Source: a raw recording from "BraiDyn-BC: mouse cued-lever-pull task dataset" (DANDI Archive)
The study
An open dataset of 25 water-restricted, head-fixed mice trained over 15 sessions to pull a lever with the right forelimb within 1 s of a tone and hold it for a water drop, with wide-field cortical imaging and behavioural measurements.

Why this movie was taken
It is one of many recordings made to follow cortical activity across learning; this excerpt was not chosen for its content. Female, 108 days, VGluT1-Cre::Ai162: excitatory neurons express GCaMP6s, imaged through intact skull as population signal, not single cells. Olfactory bulbs top, visual cortex bottom, left hemisphere left. Left panel: blue-excited fluorescence, fixed contrast. Right panel: blue minus violet dF/F, brighter = more active, against each pixel's 25th percentile in the clip, -8.0% (black) to +30.5% (white); some vessel signal may remain. Clip 0-59.4 s, 199 frames, 9 raw frames averaged each (about 0.3 s), so faster events blur. No spatial scale. Tones: 3.8, 30.7, 51.5 s (successful pulls); 11.9, 44.0 s (pulls too short). Water: 4.0, 31.6, 52.1 s. Longer lever pulls: 4.0-5.6, 12.6-14.8, 19.0-21.3, 25.3-26.8, 32.2-34.1, 35.4-37.0, 37.7-38.8, 44.5-46.1, 52.0-56.0, 56.7-57.8 s; licking accompanies many.

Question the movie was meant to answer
How does activity across the dorsal cortex relate, in place and time, to tones, pulls, licking and water?

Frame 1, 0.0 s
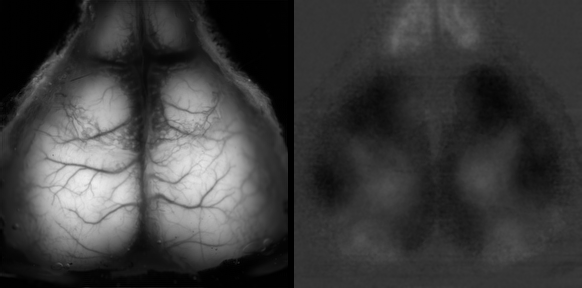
The dorsal cortex of this mouse is a sheet of interconnected areas, with frontal motor cortex behind the olfactory bulbs, somatosensory cortex behind and lateral to it, retrosplenial cortex along the posterior midline and visual cortex at the back. Its VGluT1 excitatory neurons carry GCaMP6s, so spiking and synaptic drive that raise their calcium brighten the population signal. Callosal fibres and shared thalamic and neuromodulatory input normally keep the hemispheres closely matched. The trained task should engage auditory input, motor and somatosensory cortex for the pull (mainly the left hemisphere for a right forelimb) and orofacial areas for licking; the movie asks where and when each appears.

At this moment, nearly 4 s before the first tone, the cortex is mostly low, though not strictly at rest: the lever is displaced briefly at 0.1-0.3 s, with no lick contacts and body movement at half the session average. Frontal motor and lateral, probably orofacial and whisker, somatosensory cortex lie below their own clip baseline, as does posterior medial, presumably retrosplenial, cortex. Modest activity (about 3%) occupies central somatosensory-parietal patches and weaker posterior visual ones. This pattern is nearly mirror-symmetric, which does not suggest a one-limb command; it could be the tail of an earlier movement or shared spontaneous drive. The olfactory bulbs are more active than the cortex, perhaps from sniffing, although residual blood signal could contribute.

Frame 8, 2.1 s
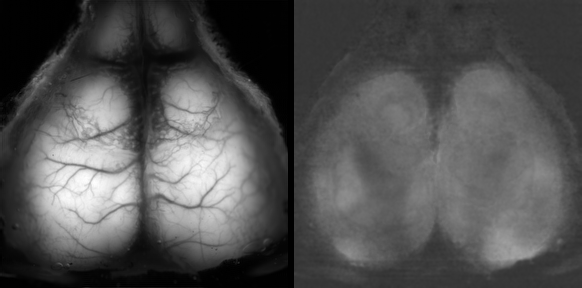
The cortex moves from its low, patchy state to broad activation well before the 3.8 s tone, so neither that tone nor its reward can be the cause. The change comes in steps. The initial sensorimotor-parietal pattern fades by 0.6 s. At 1.2 s lateral frontal and somatosensory cortex sits well below baseline on both sides while medial cortex, including presumed retrosplenial areas, has risen. From 1.5 to 2.1 s the activity spreads into frontal and then lateral cortex, filling in the limb-related somatosensory zone last.

The medial-lateral opposition suggests spontaneous switching between networks, followed by a shared drive. Gross movement is an unlikely source, because no licking is recorded and body movement stays at about half the session average. Arousal, or whisker and face movement that was not recorded here, is more plausible: in resting mice, brief whisker twitches come with cortex-wide cholinergic and noradrenergic signals (PMC10238096). Posterolateral, probably visual, cortex is strongest, especially on the right, and lateral somatosensory patches also stand out, so the shared drive is not uniform. The olfactory bulbs have meanwhile fallen back, so their early signal does not follow the cortical rise. A residual blood contribution remains possible.

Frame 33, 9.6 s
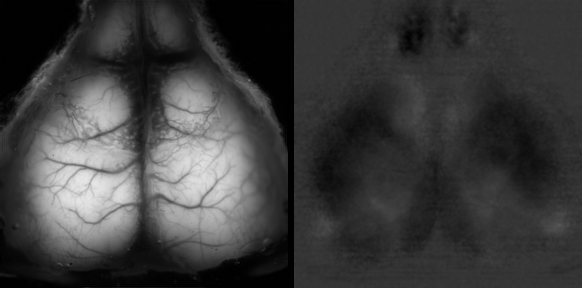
The cortex passes from one spontaneous activation through a second rise into a movement episode, then falls quiet. The first activation has faded by 3.0 s. By 3.3 s medial frontal and retrosplenial cortex are rising again, and by 3.6 s left, probably barrel, cortex is strong, almost entirely before the 3.8 s tone. At 4.5 s, during the rewarded pull, activity is widespread, with the strongest patch in left central somatosensory cortex, probably hindlimb and trunk areas beside a strong forelimb zone. Tone, pull, licking and water fall too close together to separate here. The midline streak follows the sagittal sinus, so it is probably blood or movement signal.

At 6.0 s, after release, the left sensorimotor band still dominates, at about twice the right. By 7.2-8.4 s the right side nearly matches it and anterolateral, probably orofacial, cortex strengthens. Lick contacts have ended by 6.7 s, whereas body movement averages twice the session mean from 4 to 8 s and the lever is touched briefly at 7.7 and 8.2 s, so bilateral limb and postural movement is the likelier source. Activity lasting this long probably needs continuing drive, beyond slow GCaMP6s decay. A lateral oval, probably barrel cortex, starts strong and then stays comparatively weak. The olfactory bulbs climb through the episode to a late peak, perhaps with sniffing.

By 9.6 s lateral sensorimotor cortex and bulbs are below baseline, as body movement drops to about 0.6 of average.

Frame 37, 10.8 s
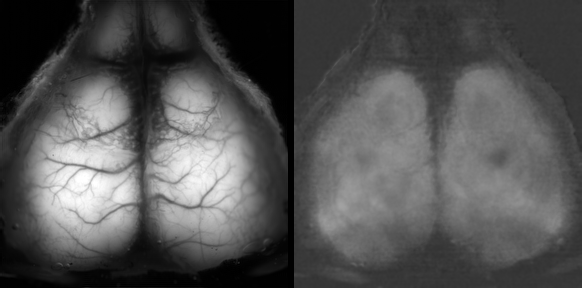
The cortex leaves its post-movement lull for another broad activation, over a second before the 11.9 s tone and with no pull or lick contact. Body movement is at its lowest so far (0.4 of the session average), so the surge is probably internally generated or tied to small face or whisker movement. At 9.9 s medial frontal cortex and strips beside the midline rise first. By 10.2 s retrosplenial and posterior medial cortex have joined while lateral sensorimotor cortex is still low. At 10.5 s frontal cortex jumps to the strongest site, anterolaterally on both sides, and lateral cortex follows, as posterior visual cortex briefly lags; by 10.8 s activity is nearly even and bilateral.

This repeats the medial-first order of 1.2-2.1 s, with limb-related somatosensory cortex again last, supporting a recurring network transition, probably with an arousal surge. Small central somatosensory patches, more obvious on the right, recover last. With no left-sided dominance, this looks unlike the earlier rewarded pull. The olfactory bulbs only return to near baseline.

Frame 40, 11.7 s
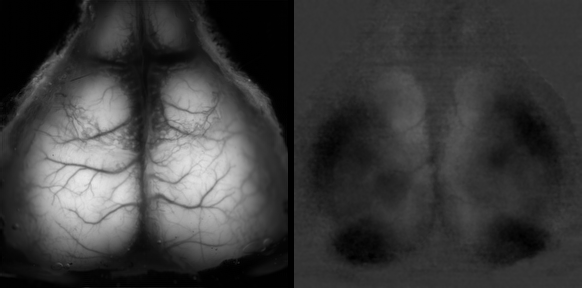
The cortex drops out of its broad activation as quickly as it entered, and the fall begins before the 11.9 s tone, so the tone cannot have triggered it. By 11.1 s activity has roughly halved, with anterolateral cortex fading faster than the posterolateral patches. By 11.4 s lateral sensorimotor and posterior visual cortex are at or just below baseline, and by 11.7 s both are suppressed on both sides, visual cortex most. A central left patch, probably trunk or parietal cortex, also dips.

GCaMP6s decays slowly, so a fall this quick suggests excitatory firing stopped abruptly, probably as shared drive was withdrawn, perhaps with added inhibition. The undershoot follows areal shapes more than vessels, favouring neurons, though delayed blood inflow could deepen it.

Medial frontal cortex stays mildly active, slightly more on the left, and a weaker medial strip persists behind it. Medial cortex also stood ahead of limb cortex at 3.3 s, before the earlier tone, although left barrel cortex was active then too. That could reflect waiting or preparation, but two cases cannot separate this from the recurring medial-lateral network switch.

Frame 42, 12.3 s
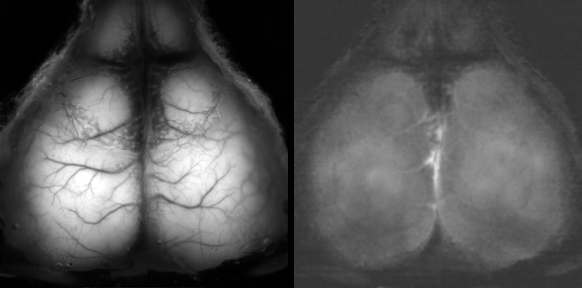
The cortex swings from suppression to broad bilateral activation within about 0.6 s, and this time the rise coincides with the 11.9 s tone and with movement: lick contacts begin at 12.0 s and the lever is touched briefly at 12.1 s. At 12.0 s medial frontal cortex strengthens on both sides and a right lateral patch, probably barrel or secondary somatosensory cortex, brightens, while posterior visual cortex remains suppressed. By 12.3 s visual cortex has rebounded and central somatosensory cortex is strongest on both sides, with a small focus on the left, probably limb or trunk area.

The mouse is therefore licking and attempting a too-short pull as the cortex rises, before the longer pull at 12.6 s. No clear auditory-cortex focus appears, and frame averaging cannot separate sound, motor command and limb or mouth feedback. The frontal-first order also resembles the spontaneous surges, so a tone-evoked arousal drive may contribute. The sudden brightening of the sagittal sinus and its branches again suggests blood or brain movement, not neurons.

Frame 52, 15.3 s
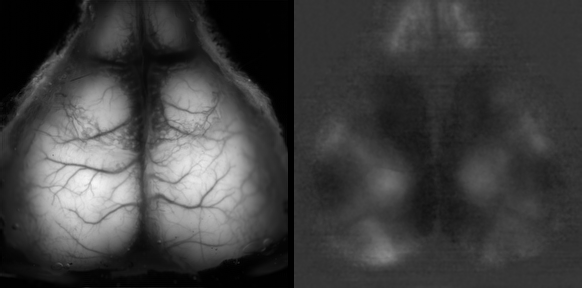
The cortex narrows its tone-time surge into a movement pattern during the long pull (12.6-14.8 s). By 12.9 s frontal activity has halved, and visual cortex dips briefly at 12.6 s before recovering, leaving oblique sensorimotor bands on both sides with a sharper left focus, probably forelimb somatosensory cortex contralateral to the pull. No water is given here, so a band like that at 4.5-6.0 s does not require reward; lick contacts last until 13.8 s and may contribute.

Activity dips near 13.5-13.8 s, then a second phase peaks near 14.4-14.7 s, after licking stops. The strongest site shifts posteromedially, probably to hindlimb and trunk cortex, while anterolateral, presumably orofacial, and visual cortex strengthen. This suggests bracing or wider body movement late in the hold. The presumed barrel ovals, active at pull onset, fade through the hold, and the olfactory bulbs rise, perhaps with sniffing.

By 15.3 s, after release, frontal and midline cortex are below baseline, with weak posteromedial and left visual remnants. This lateral-active, medial-suppressed state reverses the pattern before the tone. The sinus streak fades by 13.8 s, apart from this areal sequence.

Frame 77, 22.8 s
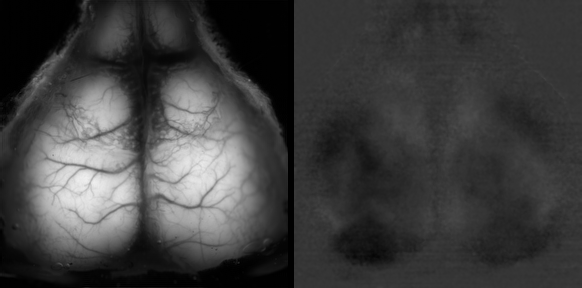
The cortex collapses, surges once without any recorded action, and then runs the pull sequence with neither tone nor water. By 15.9 s lateral cortex is well below baseline. Medial frontal cortex recovers first (16.2-16.5 s), and at 16.8-17.1 s the whole dorsal cortex surges to about 9%, with left barrel cortex strongest, although no pull or lick is listed and body movement is half of average. It is suppressed again by 18.0 s, deepest in visual cortex.

A new rise begins at 18.6 s as licking starts and the lever is touched, again medial first. At 19.2-19.5 s, early in the uncued pull (19.0-21.3 s), oblique sensorimotor bands activate on both sides, with a compact left focus, probably forelimb cortex. The strong right band suggests bilateral posture, whisking or licking too. By 20.4 s, mid-hold and as licking stops, left visual cortex dominates, the presumed barrel ovals dim and the olfactory bulbs rise modestly. Body movement is low from 20 to 22 s (0.3 of average), so this late visual phase does not need gross movement.

By 21.6-21.9 s, just after release, nearly all dorsal cortex lies far below baseline. Shared excitatory drive probably collapsed, with delayed blood inflow perhaps deepening the dip. By 22.8 s most areas have partly recovered, medial frontal cortex furthest, while left lateral and visual cortex lag.

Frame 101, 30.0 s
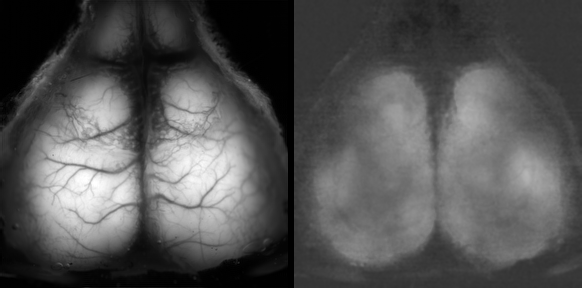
The cortex surges briefly, collapses, runs its pull sequence without a cue or water, collapses again and rebounds before the next tone. At 23.1-23.4 s nearly all of it rises to about 8% within 0.6 s, with barrel and posterolateral cortex strongest; the only recorded action is a brief lever touch at 23.4 s, after the rise began. By 24.3 s it is suppressed again, most in visual cortex.

At 24.6 s anterior frontal cortex and the barrel areas rise first, as licking starts (24.7 s), and at 24.9 s both hemispheres are active before the 25.3-26.8 s pull. The left focus at 25.2 s lies posteromedially, probably in hindlimb or trunk cortex, moves briefly to the probable forelimb site at 25.5 s and then returns. By 26.4 s frontal cortex has fallen and activity forms bands around dim presumed barrel ovals.

At 27.3-27.6 s, after release, visual cortex is strongest on both sides (up to 22%) while medial frontal cortex lies below baseline. Visual drive therefore outlasts the pull, so it probably reflects arousal, eye movement or continuing body movement rather than forelimb command. The olfactory bulbs peak slightly earlier, at 27.0 s.

By 28.8 s nearly all cortex is deeply suppressed, repeating the 21.9 s collapse. Frontal and barrel cortex recover from 29.1 s, visual cortex last, and the broad bilateral activation at 30.0 s, strongest in right lateral and medial frontal cortex, precedes the 30.7 s tone with body movement at 0.3 of average.

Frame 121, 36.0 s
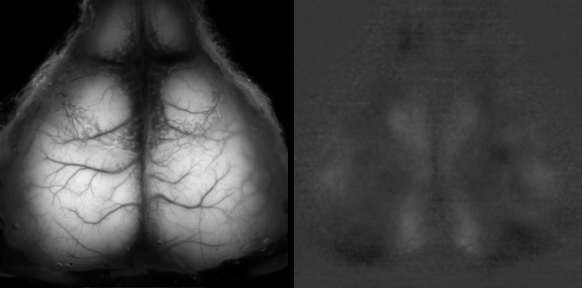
The cortex enters this trial already broadly active, including visual cortex, so the 30.7 s tone is followed only by a modest second rise after a dip at 30.6 s; no auditory focus stands out, and licking begins at 30.8 s. By 31.2-31.5 s activity contracts into sensorimotor bands, and a compact left focus, probably forelimb cortex, emerges with the short rewarded pull at 31.6 s, before the long pull (32.2-34.1 s). The focus is forming before water arrives, so water is not needed to start it. By 32.7-33.0 s the peak has moved to posteromedial, probably hindlimb and trunk, cortex on both sides while frontal cortex falls. Body movement is the highest so far (2.5 times average), which fits bracing or whole-body movement joining the limb action. Bands around dim presumed barrel ovals persist at 33.9 s as the olfactory bulbs near their peak, perhaps with sniffing during drinking.

After release and the last licks, activity fades to near baseline by 35.1 s rather than undershooting, lowest in barrel and visual cortex, leaving a faint anterolateral rim.

At 36.0 s, within the 35.4-37.0 s pull, only weak medial frontal, retrosplenial and lateral patches are active. Lever displacement therefore does not always recruit the sensorimotor sequence. No lick contact accompanies this hold and body movement is slightly below average, so licking, vigour or arousal may matter more.

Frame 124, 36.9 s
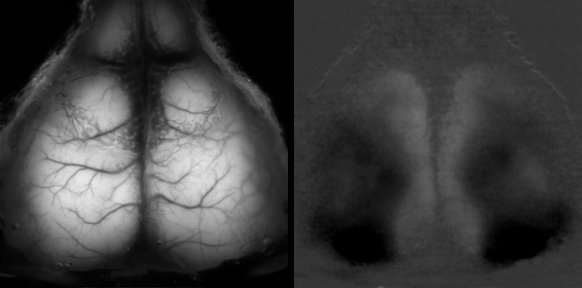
The cortex splits into an active medial network and a suppressed lateral and visual one, although the lever is still listed as pulled. At 36.3 s lateral sensorimotor cortex falls below baseline on both sides while retrosplenial cortex stays active. By 36.6 s medial frontal activity extends forward, and by 36.9 s it joins the retrosplenial strips in a continuous band beside the midline. Anterolateral frontal cortex is already recovering, but posterior visual cortex keeps falling to the bottom of the display range.

The sharp border between active retrosplenial and silent visual cortex follows areas rather than vessels, which favours neuronal reorganisation, probably withdrawn visual and somatosensory drive, over a global blood change. With no left forelimb focus and no licking, this supports the idea of a passive or low-effort hold. The pattern resembles the medial-first stage of the surges at 1.2 and 9.9 s, so another may be starting.

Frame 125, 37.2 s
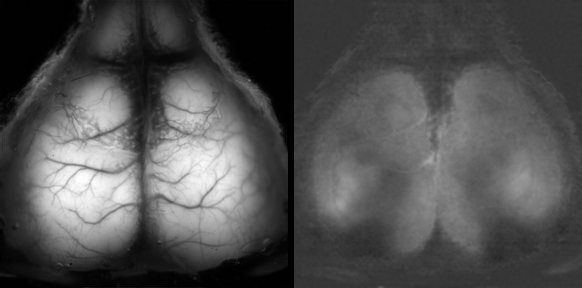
The cortex turns its medial-only state into a broad bilateral surge within about 0.3 s, just after lever release (37.0 s), as licking begins (37.1 s) and before the next pull (37.7 s). Retrosplenial and medial frontal cortex stay active while anterolateral frontal cortex fills in. Lateral somatosensory cortex jumps from suppressed to the strongest site on both sides, probably barrel cortex. Visual cortex rebounds only to about baseline, and the parietal zone between barrel and retrosplenial cortex lags.

Barrel cortex also stood out in earlier surges (3.6, 17.1, 29.4 s), ahead of the limb zone, so it is an early part of many surges rather than their last step. Mouth and whisker movement at lick onset could add sensory drive here; the near symmetry argues against right-forelimb feedback alone. The same presumed barrel ovals faded as the earlier pulls proceeded, so their recruitment is separable from the sustained pull pattern. The sharp lines along the sinus and a joining vein are probably blood or brain movement.

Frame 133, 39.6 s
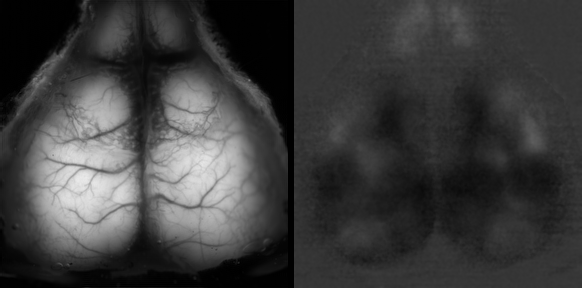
The cortex turns the surge into the pull sequence again, without tone or water but with licking (37.1-38.6 s). At 37.5 s, just before the 37.7-38.8 s pull, activity fills both hemispheres, including visual cortex. By 38.1 s, mid-pull, frontal cortex has dropped and central sensorimotor bands dominate on both sides, with a compact left focus, probably forelimb cortex, and a weaker right match. By 38.4-38.7 s visual cortex leads on the left, barrel ovals dim, retrosplenial cortex falls below baseline and the olfactory bulbs rise.

The 35.4-37.0 s pull lacked this sequence. Body movement averages much the same around both (about 0.7-0.8 of the session mean), so the recorded difference is licking rather than gross vigour, probably with a change of arousal or engagement. After release, at 39.3 s, anterolateral, presumably orofacial, cortex is strongest, more so on the right. Lick contacts ended 0.7 s earlier, so this may be residual calcium or jaw and face movement. By 39.6 s most cortex is slightly below baseline, a mild version of the post-pull collapse, while this rim fades last. The sinus streak brightens again at 38.7 s beside falling medial cortex, supporting a non-neuronal source.

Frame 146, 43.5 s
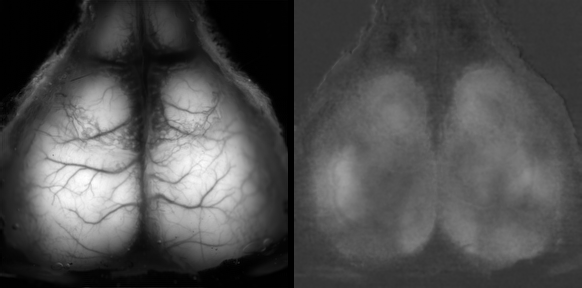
The cortex completes a further brief activation and a deep collapse with no long pull, then surges again before the 44.0 s tone. At 40.2 s retrosplenial cortex recovers first, while visual cortex stays suppressed. A broad rise at 40.5 s coincides with a short lick bout (40.4-40.7 s) and a lever touch. By 40.8 s visual cortex leads on both sides, with weaker central sensorimotor activity on the left. This resembles the late-pull pattern, so that stage does not need sustained lever displacement. The bright sinus streak, likely blood or brain motion, fits the brief action.

By 41.4 s nearly all cortex has fallen except left visual cortex, and by 41.7 s the collapse is near-total. Visual cortex then reaches its own low at 42.0 s but is back above baseline by 42.6 s, while lateral somatosensory cortex stays suppressed to 42.9 s. Visual cortex fell with lateral cortex at 36.9 s, so the two are separable.

At 43.2 s retrosplenial and medial frontal cortex lead, and by 43.5 s both hemispheres are active, with presumed barrel cortex strongest, especially on the left. No lick or lever contact is listed and body movement is 0.4 of average, so whisking or arousal may drive it; anticipation is possible, but surges also occur away from tones.

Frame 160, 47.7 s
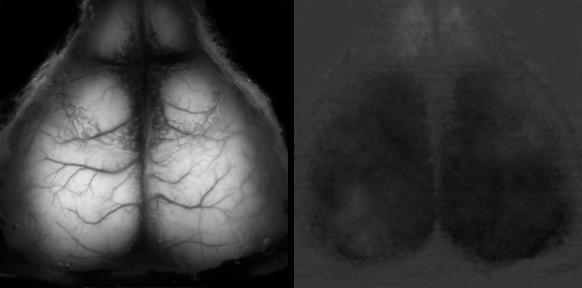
The cortex runs its pull sequence in an unrewarded trial, then stays active beyond the first lever release before falling. Left visual cortex alone has already dropped by 43.8 s and is below baseline at 44.1 s, just after the tone, so visual drive can differ between hemispheres and the drop is not a response to the tone. Frontal and presumed barrel cortex stay active then, and no auditory focus appears.

Licking begins at 44.2 s and activity rises again at 44.4 s, around the onset of the pull (44.5-46.1 s). By 45.0 s, mid-pull, a compact left focus, probably forelimb cortex, is nearly matched by a right band, and visual cortex has rebounded on both sides. By 45.6 s activity surrounds dim barrel ovals, retrosplenial cortex is suppressed and the olfactory bulbs are up. Reward is not needed for this pattern.

Around release, at 46.2 s, activity rises again, with left posterolateral and right anterolateral foci, and at 47.1 s left visual cortex leads. Licking until 46.8 s and a second short pull (46.6-46.9 s) probably sustain it, perhaps as a search for water. The fall below baseline at 47.7 s comes about 0.8 s after these last contacts, suggesting that it follows the end of the whole action rather than the first lever release.

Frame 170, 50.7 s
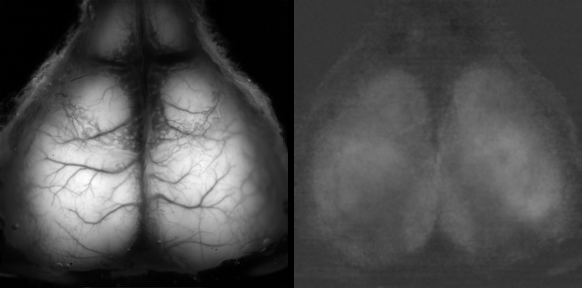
The cortex rebounds only briefly from the 47.7 s fall, drops further, then recovers into another surge, with no tone, water or long pull. The brief rebound at 48.3 s follows a single lick (48.0 s) and lever touch (48.1 s). Central somatosensory activity is then slightly stronger on the right (about 7% against 5%), with weaker left and visual patches, perhaps from bilateral or postural movement. The right focus survives at 48.6 s as medial frontal and right visual cortex fall.

By 49.2 s suppression is near-total and deepest in visual and retrosplenial cortex; only small patches persist, chiefly one in left lateral cortex, probably barrel. The 47.7 s fall therefore did not simply end the active episode.

The recovery starts laterally this time: at 49.5 s posterolateral, probably barrel, patches rise on both sides with weak frontal activity, while retrosplenial cortex is still at about -6%. By 49.8 s medial cortex has reached baseline, while oblique sensorimotor strips lag. These fill in by 50.1 s, and by 50.7 s right lateral somatosensory cortex leads, retrosplenial strips are active and medial visual cortex lags. Medial-first recovery is therefore frequent, not obligatory. Body movement is half of average and no lick is recorded, so a spontaneous arousal or whisking surge is likely, though anticipation of a tone remains possible.

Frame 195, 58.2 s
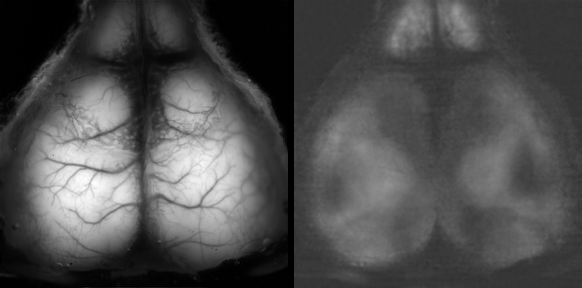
The cortex runs its strongest movement episode yet, during the rewarded four-second pull. The previous surge has already collapsed below baseline by 51.3 s, so this 51.5 s tone, unlike earlier ones, meets a globally low cortex. At 51.6 s anterior frontal cortex rises alone on both sides to about 12%, as licking begins and before the 52.0 s pull; this is probably anterolateral motor cortex, which is required for planning directional licking (PMC10620095). By 51.9 s activity is broad and limb cortex has joined, with no clear auditory focus. From 52.8 to 54.0 s posteromedial, probably hindlimb and trunk, cortex saturates the display on both sides. The right band equals or exceeds the left, so right-forelimb feedback alone cannot explain it; bracing, with drinking, is likely, and body movement is twice the average.

The posteromedial patches fall to about a third of that peak by 55.2 s, still within the hold, then rise again. At 54.6 s frontal cortex is low, and dark vessels there suggest blood deepens the dip. Small foci behind both dim barrel ovals may be auditory or lateral visual cortex. Frontal, orofacial and limb cortex strengthen from 55.5 s and peak at 56.4 s, as licking resumes (56.3 s) and before the second pull (56.7-57.8 s), during which they decline.

By 58.2 s, after release, the bands have faded but remain above baseline. The olfactory bulbs, which dipped at 54.9 and 57.0 s, are high again, perhaps from sniffing.

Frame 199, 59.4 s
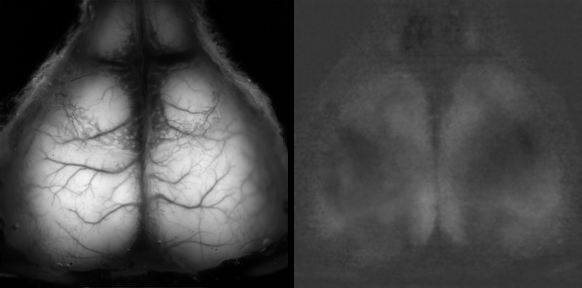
The cortex finishes its long movement episode with a mild undershoot, then begins a medial-first recovery, with no tone, water, lick or long pull listed and body movement down to half of average. At 58.5 s the sensorimotor bands and a right anterolateral, perhaps orofacial, remnant fade. By 58.8 s, about 1 s after release, most areas lie a few percent below baseline, shallower than the earlier deep collapses; visual cortex keeps falling to 59.1 s. The olfactory bulbs drop from high to about baseline within 0.6 s, so sniffing or wider movement probably ended along with the cortical drive.

At 59.1 s frontal cortex recovers first, while visual cortex stays suppressed. By 59.4 s retrosplenial strips are strongest, anterolateral and posterolateral cortex follow, and limb-related sensorimotor cortex still lags. This repeats the order at 1.2 and 9.9 s and suggests another surge is starting, though the clip ends before showing it.

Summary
The dorsal cortex is a set of linked areas whose excitatory neurons report population activity through GCaMP6s. Over this minute it mostly switched between three bilateral states. In one, medial frontal and retrosplenial cortex were active while lateral sensorimotor, and often visual, cortex was suppressed (11.7, 36.9 s). In the second, nearly all cortex surged for a second or so (2.1, 10.8, 17.1, 23.4, 30.0, 43.5, 50.7 s), before tones and away from them, with body movement at half of average or less; arousal or unrecorded whisker and face movement probably drives these. In the third, pulls accompanied by licking brought oblique sensorimotor bands, often with a compact left focus at the probable forelimb site (12.9, 19.5, 31.5, 38.1, 45.0 s), or posteromedially (4.5, 25.2 s). Posteromedial, probably hindlimb and trunk, cortex or visual cortex then often strengthened while frontal cortex fell and the olfactory bulbs often rose. The four-second rewarded pull gave the strongest episode (52.0-56.0 s). Deep collapses followed both movement (21.9, 28.8 s) and brief surges with little or no action (24.3, 41.7, 49.2 s), probably through withdrawn drive, perhaps deepened by blood inflow; milder ones ended other episodes (39.6, 47.7, 58.8 s).

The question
Partly. Limb sensorimotor activity followed body movement closely across 2 s bins (correlation about 0.86), whereas medial frontal cortex hardly did (0.16); both figures were similar in this mouse the day before. In other mice, too, movement correlates are strongest in primary motor and somatosensory cortex (PMC8324299). The bands appeared with or without tone or water (19.5, 25.2, 38.1, 45.0 s), but every long pull that showed them came with licking, and the one without licking (35.4-37.0 s) lacked them, so this clip cannot separate pulling from licking or posture. Tones evoked no clear auditory focus. Cortex was already rising or active before 3.8, 30.7 and 44.0 s; at 11.9 and 51.5 s activity rose from a low state, but licking began within about 0.1 s. Licking had the clearest candidate site: anterior frontal cortex rose first at 51.6 s and early at 24.6 s, although a surge without licks also reached it (10.5 s). Water had no separable signature, because it came within 0.2-0.9 s of the tone and overlapped licking and pulling. One minute and 0.3 s averaging limit timing.

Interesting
1. Medial or anterior frontal cortex led most surges, and limb-related or visual cortex usually came last (1.2, 9.9, 29.1, 36.9 s), with an exception led by presumed barrel cortex (49.5 s). This could be a network transition driven by arousal. The order is moderately certain, its cause uncertain. Test: align full-rate imaging to pupil size and face movement, then silence medial frontal or retrosplenial cortex.

2. Presumed barrel cortex was strong in surges and at action onset (3.6, 17.1, 37.2, 43.5 s) but faded within about a second as pulls continued (26.4, 38.4, 45.6 s). Whisker input may be gated during forelimb action, or whisking may simply stop. The contrast is fairly sure, the area's identity less so. Test: map barrels with whisker stimulation, film whiskers, and stimulate them during pulls.

3. The olfactory bulbs often rose late in pulls and fell with the cortex at 9.3 and 58.8 s. Sniffing may be coupled to effort or reward seeking, though blood or motion could contribute; confidence is low. Test: record respiration and repeat in mice expressing calcium-insensitive GFP.

